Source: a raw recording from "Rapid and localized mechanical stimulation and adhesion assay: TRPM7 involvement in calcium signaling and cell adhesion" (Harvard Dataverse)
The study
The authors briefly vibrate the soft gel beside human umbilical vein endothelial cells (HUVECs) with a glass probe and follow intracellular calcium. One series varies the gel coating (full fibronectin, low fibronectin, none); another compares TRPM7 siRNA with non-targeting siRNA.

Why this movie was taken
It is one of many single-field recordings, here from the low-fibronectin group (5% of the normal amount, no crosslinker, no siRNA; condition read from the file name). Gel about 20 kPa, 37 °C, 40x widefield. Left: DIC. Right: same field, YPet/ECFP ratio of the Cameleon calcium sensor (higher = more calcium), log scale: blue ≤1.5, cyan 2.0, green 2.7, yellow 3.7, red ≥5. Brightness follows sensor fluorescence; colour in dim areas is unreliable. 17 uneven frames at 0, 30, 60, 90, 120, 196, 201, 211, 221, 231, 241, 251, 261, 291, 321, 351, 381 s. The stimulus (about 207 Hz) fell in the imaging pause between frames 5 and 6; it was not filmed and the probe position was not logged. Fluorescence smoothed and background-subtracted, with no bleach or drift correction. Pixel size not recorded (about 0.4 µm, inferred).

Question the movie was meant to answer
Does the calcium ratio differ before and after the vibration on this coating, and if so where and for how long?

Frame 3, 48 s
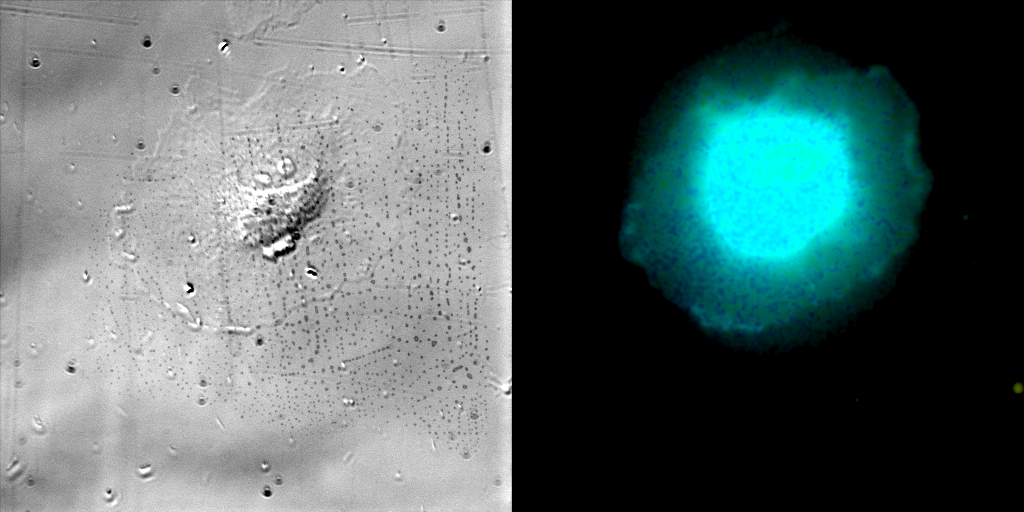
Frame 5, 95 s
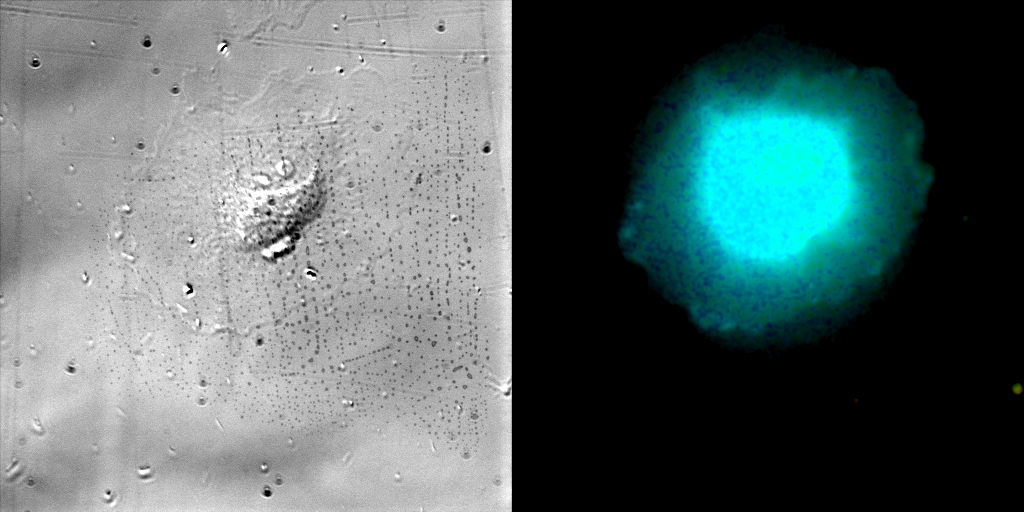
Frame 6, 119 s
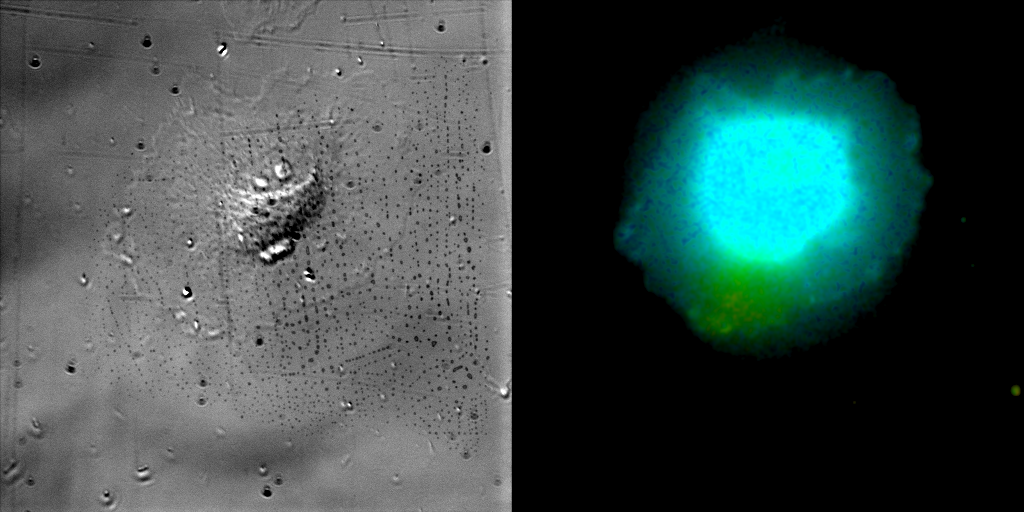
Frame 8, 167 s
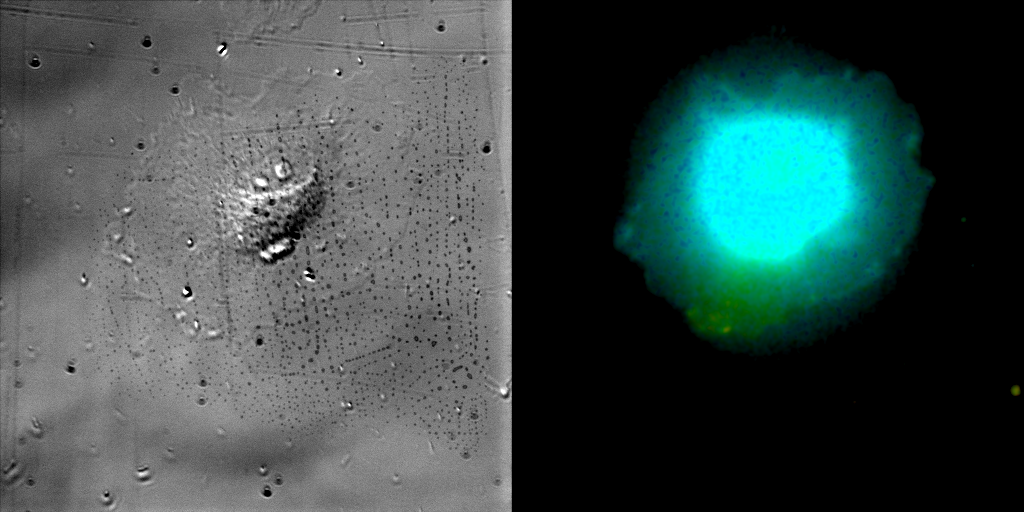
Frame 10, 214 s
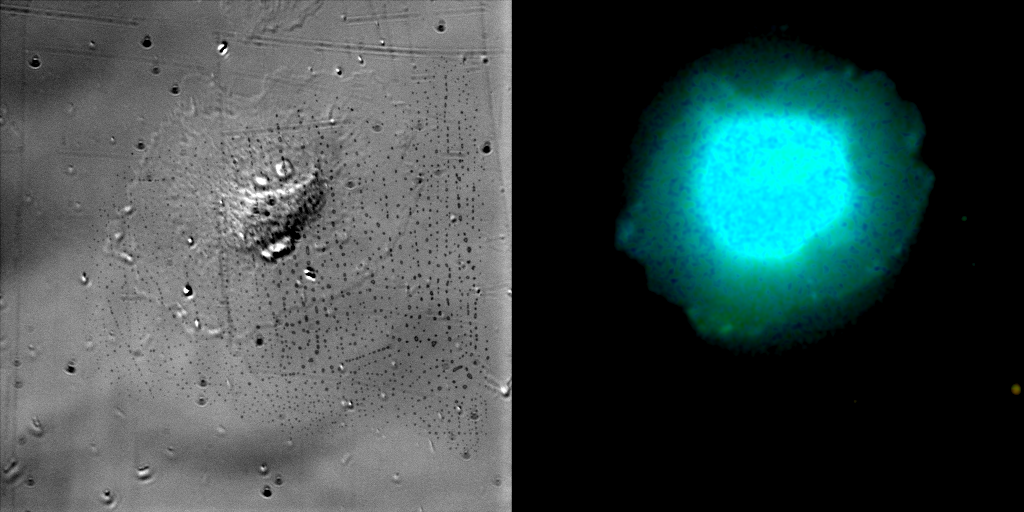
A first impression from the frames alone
Calcium peak moves outward and the margin climbs after vibration, so a source near the edge probably stays active or starts late. Seen: at frame 6 (196 s) Cameleon is highest in mid-lamella. At frame 7 (201 s) the area beside the margin has climbed above the earlier mid-sector maximum, and the centre's adjoining border rises slightly. By frame 8 both parts fall. Known: passive diffusion smooths a peak and cannot lift a neighbouring region above the earlier maximum, except where local volume, buffering or sensor response differ. Inference: channels or ER near the edge were still delivering calcium between 196 and 201 s, or a second source switched on at the edge. If the vibration ended well before 196 s, this would be an after-response (sustained gating, store-operated entry or local release) rather than opening only during stretch. The exact stimulus time within the 120-196 s pause is not logged, so the delay is unknown.

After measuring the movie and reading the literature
Calcium keeps rising at one cell's edge
In one of four responding endothelial cells, the edge nearest the response rose above every earlier calcium reading five seconds after the first picture that followed a brief shake of the gel, which suggests, but does not prove, that calcium was still being delivered there after the shaking had stopped.

The count comes first: the edge overtook the earlier peak in 1 of 4 responding cells, and in none of the five other recordings opened. The decisive test, separating continuing delivery from sensor lag, could not be run.

A HUVEC on sparsely coated gel was shaken locally. The first picture afterwards (196 s) shows raised calcium in one sector of the lower lamella, highest 30-40 px inside the edge. Five seconds later the edge is highest. The margin goes from 2.64 to 2.98 while mid-sector is nearly flat and the inner part slips from 2.45 to 2.41; baseline scatter is 0.01-0.03. The overtaking holds at all five averaging sizes and exceeds any baseline fluctuation. The picture hardly moves between these frames. A background error large enough to cancel the gain would push the opposite margin far above or below what is seen. The data are smoothed, background-subtracted 8-bit displays, so a purely local error is not fully excluded. The centre border does not measurably rise.

Spreading alone does not reproduce the gain: source-free runs lower the margin even with a generous haze correction (at most 0.79 against 1.26). Applied elsewhere, the same test flags a visible wave and is nearly silent during decay at 2-10 um2/s, but misfires at 30. Summed excess signal rises about 6% before falling by a third. A lagging sensor could mimic both if margin calcium was about 1.3-1.7 at frame 6 rather than the displayed 0.88. Either way, the edge received its calcium later than mid-lamella did. I put continuing delivery at about 55% and lag at 28%.

The authors state that vibration was over when imaging resumed, so this is an after-response. Which channel or store is responsible, and whether there are one or two sources, is untested.

By the weaker test, gain beyond spreading, 3 of 4 responders qualify, including one low-fibronectin cell whose old peak fell while its margin bins rose, and a fully coated cell with a cell-wide wave; one responder only decayed. Small later rebounds in this cell are too weak to carry weight.

The nearest paper opened, on astrocytes, already reports calcium peaking about 4 s after a 15 ms pulse, with the strained edge first. The same laboratory showed that responses to gel vibration in HUVECs depend on entry. What is left is the reversed order, interior then edge, in a single cell: a new case of a known kind. Imaging at 1 s or faster through the stimulus, with entry and store blockers, would decide.

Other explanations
1. Sensor lag (or sequential donor and acceptor exposure) after delivery ended just before 196 s. About 28%. For: numbers above show it is feasible, and it also accounts for the 6% rise in total. Against: a uniform lag alone does not make the edge follow mid-lamella, so the edge must still have received its calcium later than mid-lamella did. Lag could not be tested.

2. Redistribution from a mid-lamella maximum hidden by out-of-focus resting light. About 8%. For: in the haze-insensitive map the inner frame-6 peak is almost as high as the frame-7 margin spot. Against: the haze-corrected run reaches 0.75 of 1.26, and the total rises. The correction assumes a sheet of even thickness.

3. Background, drift, focus, smoothing or 8-bit display. About 4%. Against: opposite margin does not rise, no movement, gain survives 41-px averaging, required background error excluded by opposite margin. Remaining risk: the deposited images are already smoothed and background-subtracted, and a purely local background error next to the sector was not tested.

4. Small membrane tear leaking until resealed: a sub-case of the favoured explanation, not testable here. For: local decay over about 25 s. Against: sensor brightness is not lost.

5. Lasting pull of gel after probe lift: not supported; sector shift at frame 6 (3-4 px) is mostly shared by distant debris (2-3 px).

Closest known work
Nearest: PMC5864927 (opened, passages). Astrocytes given a 15 ms shear pulse: calcium peaks about 4 s later at the strained edge, and the authors stress that the rise is far delayed from the end of the stimulus. Differs: cell type, stimulus, and edge leads the cell body; here the edge peaks after mid-lamella. That reversed order in one HUVEC is all that is left as new.

PMC3203865 (opened, passages and Results): same laboratory, HUVECs, Cameleon, gel vibration; local and global responses, EGTA abolishes most, thapsigargin or U73122 leaves mainly local ones. Differs: three coarse regions; no peak shift or continuing-source test in what I read.

PMC5960674 (opened, passages): optical-trap pulses; local maximum about 5 s after stimulation, then spread. Differs: neuronal line.

PMC4337650 (opened, passages): laser-tweezer force in stem cells; influx after about 20 s, ER release after about 100 s. Differs: force protocol.

PMC4422584: source paper, opened. PMC2917357: abstract only, cell softening after transient stretch; background.

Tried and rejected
Rise of the centre border: within noise. Later rebounds as proof of an excitable edge: withdrawn as weak, because adjacent wedges rise too and other wedges change by up to 0.068. Residual gel strain: first tile tracking was contaminated by fixed camera dust; distant debris moved similarly. Outward edge shift at frame 6 (5.5 px): probably drift plus brightening at a fixed threshold; only 0.5 px between frames 6 and 7. Diffusion test at 30 um2/s: false positives in decaying pairs. First excess-signal script failed and was rerun. Literature searches on stretch, flickers and membrane repair found no matching edge-after-interior report.

